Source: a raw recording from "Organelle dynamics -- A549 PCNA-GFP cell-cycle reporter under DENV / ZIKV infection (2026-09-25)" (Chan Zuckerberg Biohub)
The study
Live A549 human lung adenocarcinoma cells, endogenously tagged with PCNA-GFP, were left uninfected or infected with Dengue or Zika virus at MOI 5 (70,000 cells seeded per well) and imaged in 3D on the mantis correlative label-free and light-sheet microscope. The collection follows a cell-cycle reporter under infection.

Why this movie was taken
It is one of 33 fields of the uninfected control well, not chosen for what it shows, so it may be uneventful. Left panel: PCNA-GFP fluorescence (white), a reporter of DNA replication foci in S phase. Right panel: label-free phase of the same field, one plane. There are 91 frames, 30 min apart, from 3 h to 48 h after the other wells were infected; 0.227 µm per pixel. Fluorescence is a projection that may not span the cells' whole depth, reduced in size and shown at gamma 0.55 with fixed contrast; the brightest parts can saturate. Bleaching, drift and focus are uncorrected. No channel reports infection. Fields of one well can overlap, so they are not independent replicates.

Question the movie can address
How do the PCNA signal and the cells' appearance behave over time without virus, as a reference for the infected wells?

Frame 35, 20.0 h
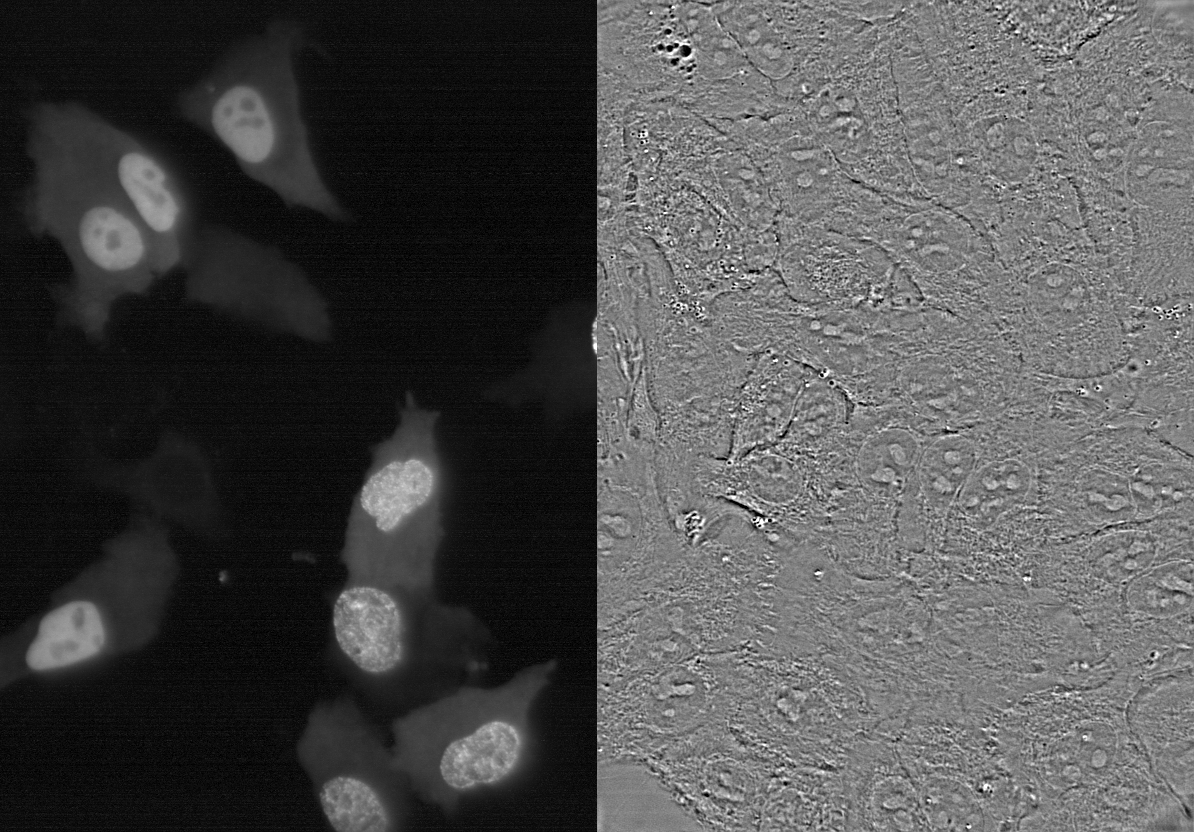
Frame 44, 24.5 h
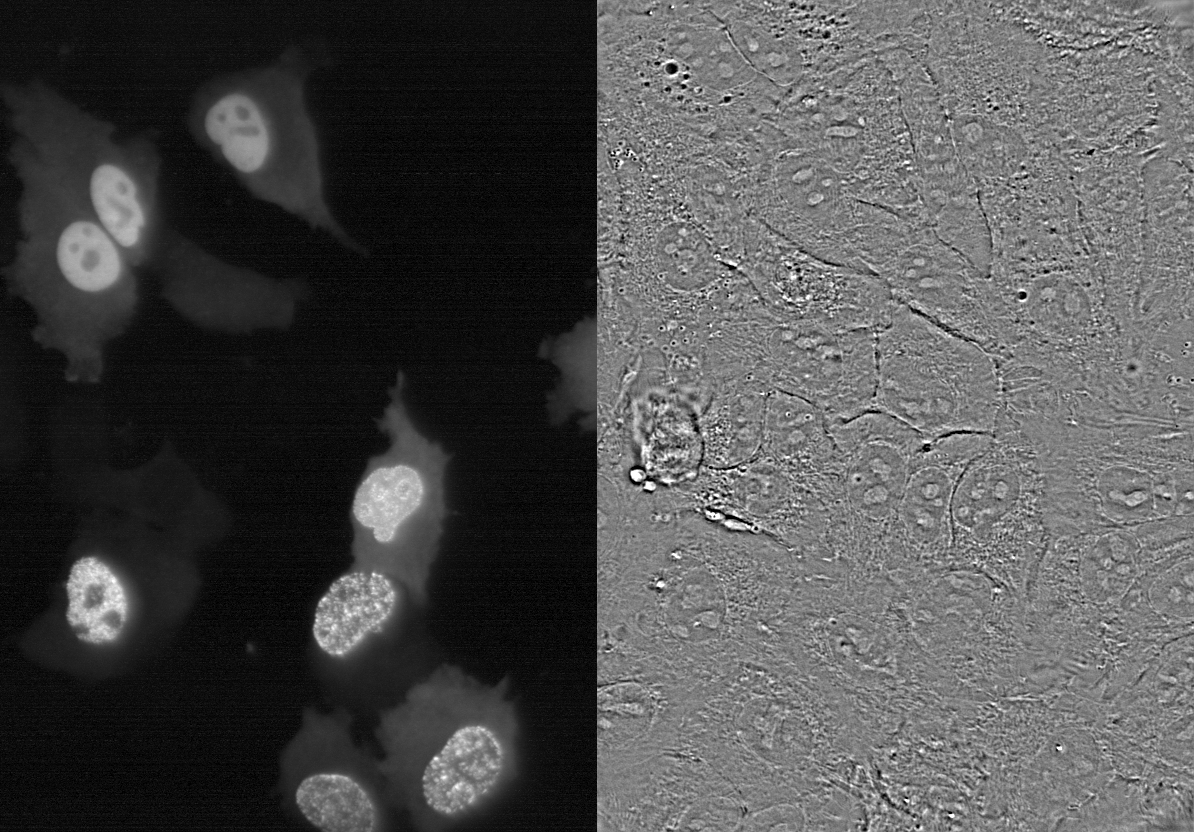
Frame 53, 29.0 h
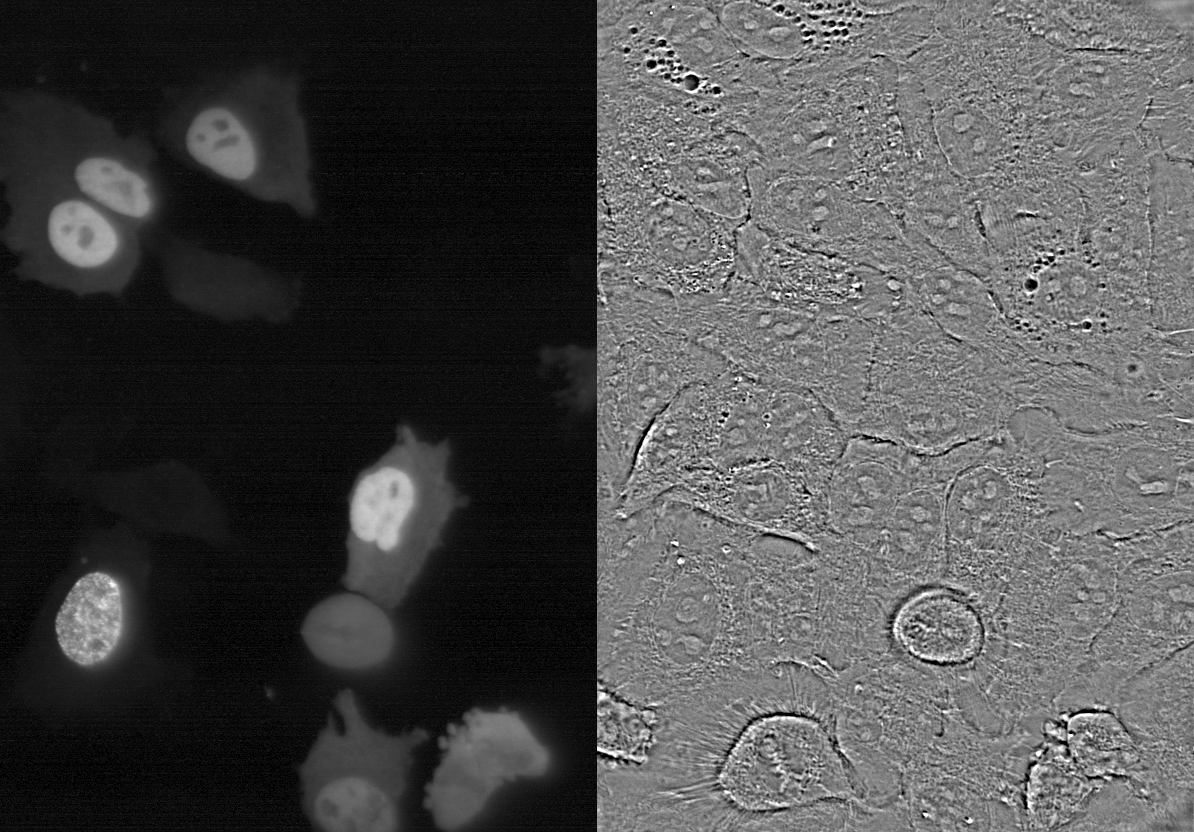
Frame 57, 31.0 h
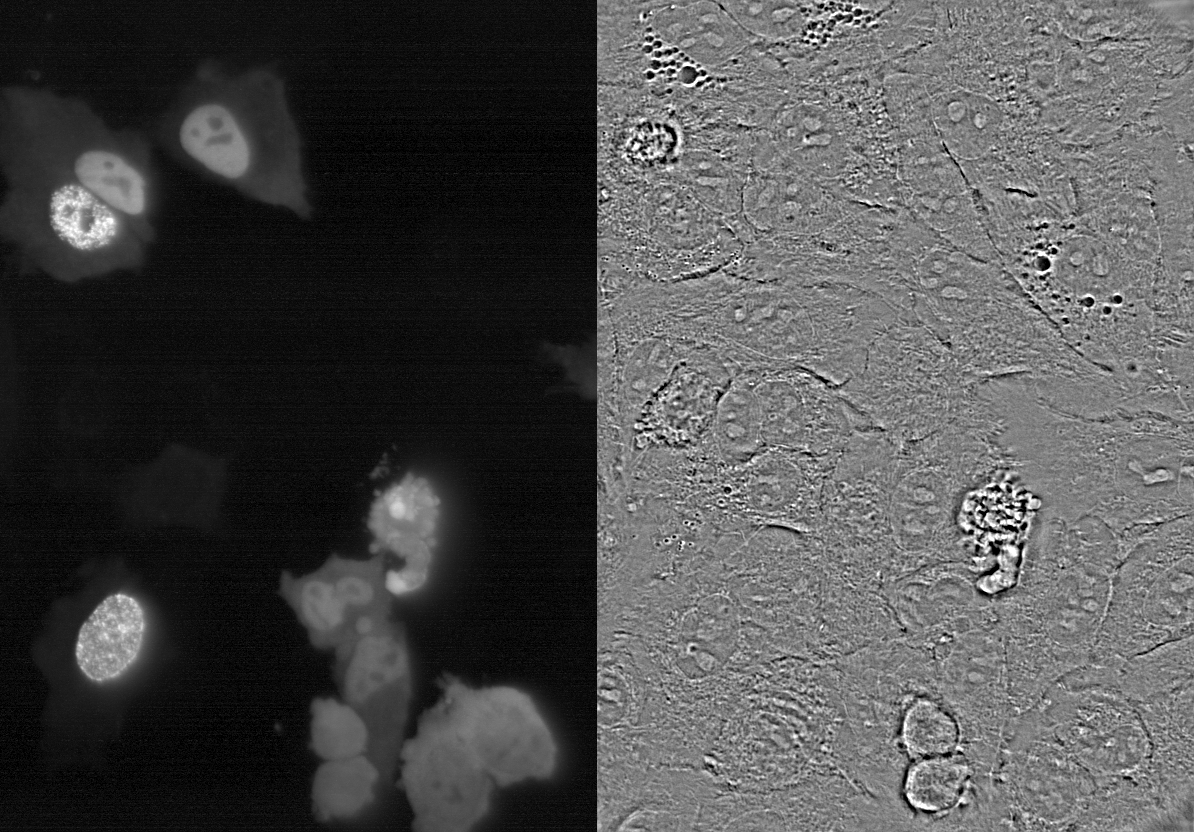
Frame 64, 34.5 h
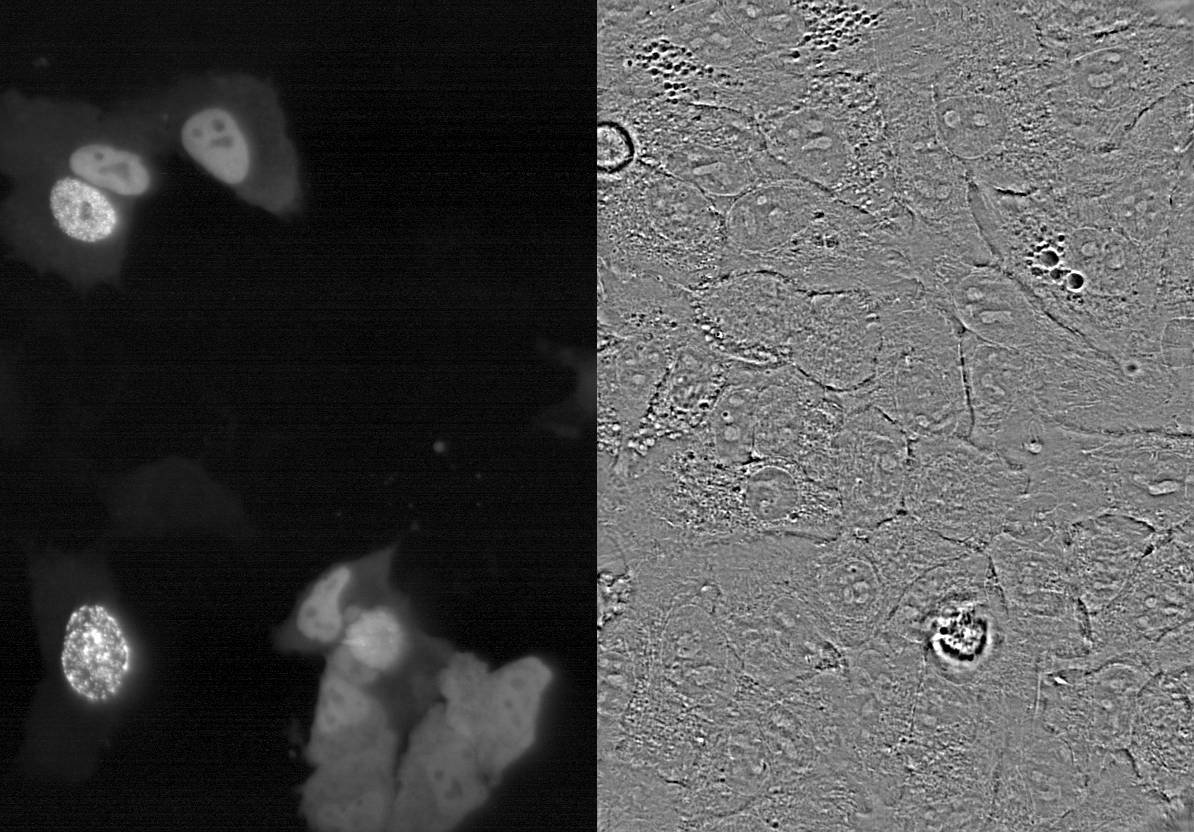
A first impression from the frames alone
S phase fades out without a clear late-S stage, and the cell then dies. Frames: near 24.5 h this nucleus shows weak PCNA texture with ring-like accumulations, probably around nucleoli, over a high diffuse background. The texture fades through 26-27 h and is smooth by 28.5 h. At no point do the large, separate late-S foci appear that its sister, the lower cells, the left cell and the upper cells all show. The nucleus stays bright and compact, then the cell collapses and blebs by 30.5-31.0 h without rounding for mitosis. Established: late foci mark heterochromatin replication, and PCNA must be unloaded when synthesis ends. Inference: replication stopped or PCNA came off early, leaving heterochromatin under-replicated, and the cell died from that. Alternatives are dim late foci hidden by a thick, folded nucleus, or death by an unrelated cause. This is one cell, but in this field the atypical S phase precedes the only clearly tracked death of a tagged cell.

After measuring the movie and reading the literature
One cell skips bright late-replication foci, then dies
In uninfected lung cancer cells, 1 of 22 measured DNA-copying phases ended with its replication spots dimming away instead of gathering into large bright spots, and that one cell died about two hours later while its sister divided.

What is untested comes first. No channel shows DNA content, new DNA, damage or caspase activity, and the z-stack was not available. So whether heterochromatin was left uncopied, and whether that killed the cell, cannot be told.

The event itself is seen. A PCNA-GFP mother divides at about 6 h into two daughters that enter S phase about an hour apart. The upper daughter is born with a lobed nucleus carrying a bud. Both pass through early speckles and even texture, and the upper one shows rings round nucleoli and a dotted rim at frames 39-43, a recognised mid-S pattern. The sister then gathers PCNA into large bright foci, becomes smooth and divides at frames 53-54. The upper cell keeps only faint dots, is smooth at frame 52, and shrinks and blebs at frame 56 without rounding.

By focal contrast it is 1 of 22 S-phase endings in five uninfected fields: 0.167 against 0.249-0.422 for the other 21. The fields may overlap, and broken tracks were left out. In absolute texture the margin is thinner (0.087 against a next lowest of 0.107), because this nucleus also has a high diffuse signal. Its own absolute texture nevertheless halves (0.085 to 0.037), so dilution is not the whole story.

The first account needs two corrections: fading starts near 21.5 h, and S phase was not clearly cut short. By eye it lasts 16 h against the sister's 14; by a fixed threshold 13.5 against 14.0. That fits weak, slow late replication somewhat better than an early stop, by inference only.

Could the projection have produced it? Possibly in part. It may not span the nucleus, and edge slope falls during the fade, though it falls similarly in the sister. Against this, fine dots stay resolved until frame 51, the touching sister shows late foci at the same time, and lobed nuclei in four other fields show theirs.

The link to death is one cell. In field 0050 a lobed cell also died while its sister divided, but with S texture still present, so it is not a repeat; it shows that such deaths can occur without this fading.

No paper accompanies the data. The nearest paper opened, PMC3447815, reports loss of mid- and late-S patterns under low-dose hydroxyurea in cells that finish a doubled S phase. What remains new is one untreated cell that keeps the perinucleolar stage, lacks visible late foci, and dies. Its use is as a measurable flag that could be scored against fate in all 99 fields.

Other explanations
1. First reader: replication stopped or PCNA came off early, leaving heterochromatin uncopied, which killed the cell (about 15%). For: no late foci. Against: weak foci persist for hours and S is not clearly shortened.
2. Common cause: a poorly inherited genome or sick cell, so odd S and death are parallel (about 20%). For: U was born with a lobed, budded nucleus. Against: lobed nuclei in fields 0011, 0104, 0050 and 0133 reach late foci, so lobing alone is not enough.
3. Late foci present but lost by depth, folding, the projection or slight defocus (about 15%). For: the projection may not span the cell; high diffuse signal; edge slope falls. Against: fine dots and rim are resolved through frame 51; U's smooth-state edge slope (0.12-0.13) matches other smooth nuclei (0.12-0.14); the touching sister shows late foci at the same time.
4. Death process strips PCNA from chromatin (about 5%). Against: decline starts about 9 h before collapse; the dying cell in field 0050 kept texture to its last intact frame.

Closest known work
Nearest opened: PMC3447815, live endogenous PCNA chromobody in HeLa; low-dose hydroxyurea abolishes mid- and late-S focus patterns although cells slowly complete S. Same: weak foci, no late pattern. Different: drug treated, nucleolar stage also lost, S doubled, no death described in the parts read. It also warns that large late foci may partly reflect GFP-PCNA over-expression. Left as new: only a single untreated cell that keeps the perinucleolar stage, lacks visible late foci, and dies before mitosis.
PMC5464964 (opened, keyword passages only): endogenous PCNA cell-cycle reporter; no such event in the passages returned.
Not opened, abstract openings only: PMC9226383 (synthesis persists through G2 under mild replication stress); PMC5364389 (spontaneous S-phase damage and p21); PMC7349641 (p21 displaces PCNA partners in S).

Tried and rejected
Dilution by high diffuse signal: rejected as the sole cause, since absolute SD halves, but it contributes. Saturation: at most 5 px in U. Field-wide focus or brightness change: the touching sister shows strong foci. Lobing as sufficient cause: lobed nuclei in four other fields show late foci. Shortened S: not supported. Repeat in field 0050: rejected, that cell died in S texture with no smooth interval. Edge test gave NaN first, redone. First tracking run printed nothing, rerun. Tracks broken at contacts or S phases cut by the movie's end were left out, so 22 is not a full census. Fates of the other 21 were not scored systematically; several were seen to divide. Not run: z-stack, the other 28 control fields, infected wells.

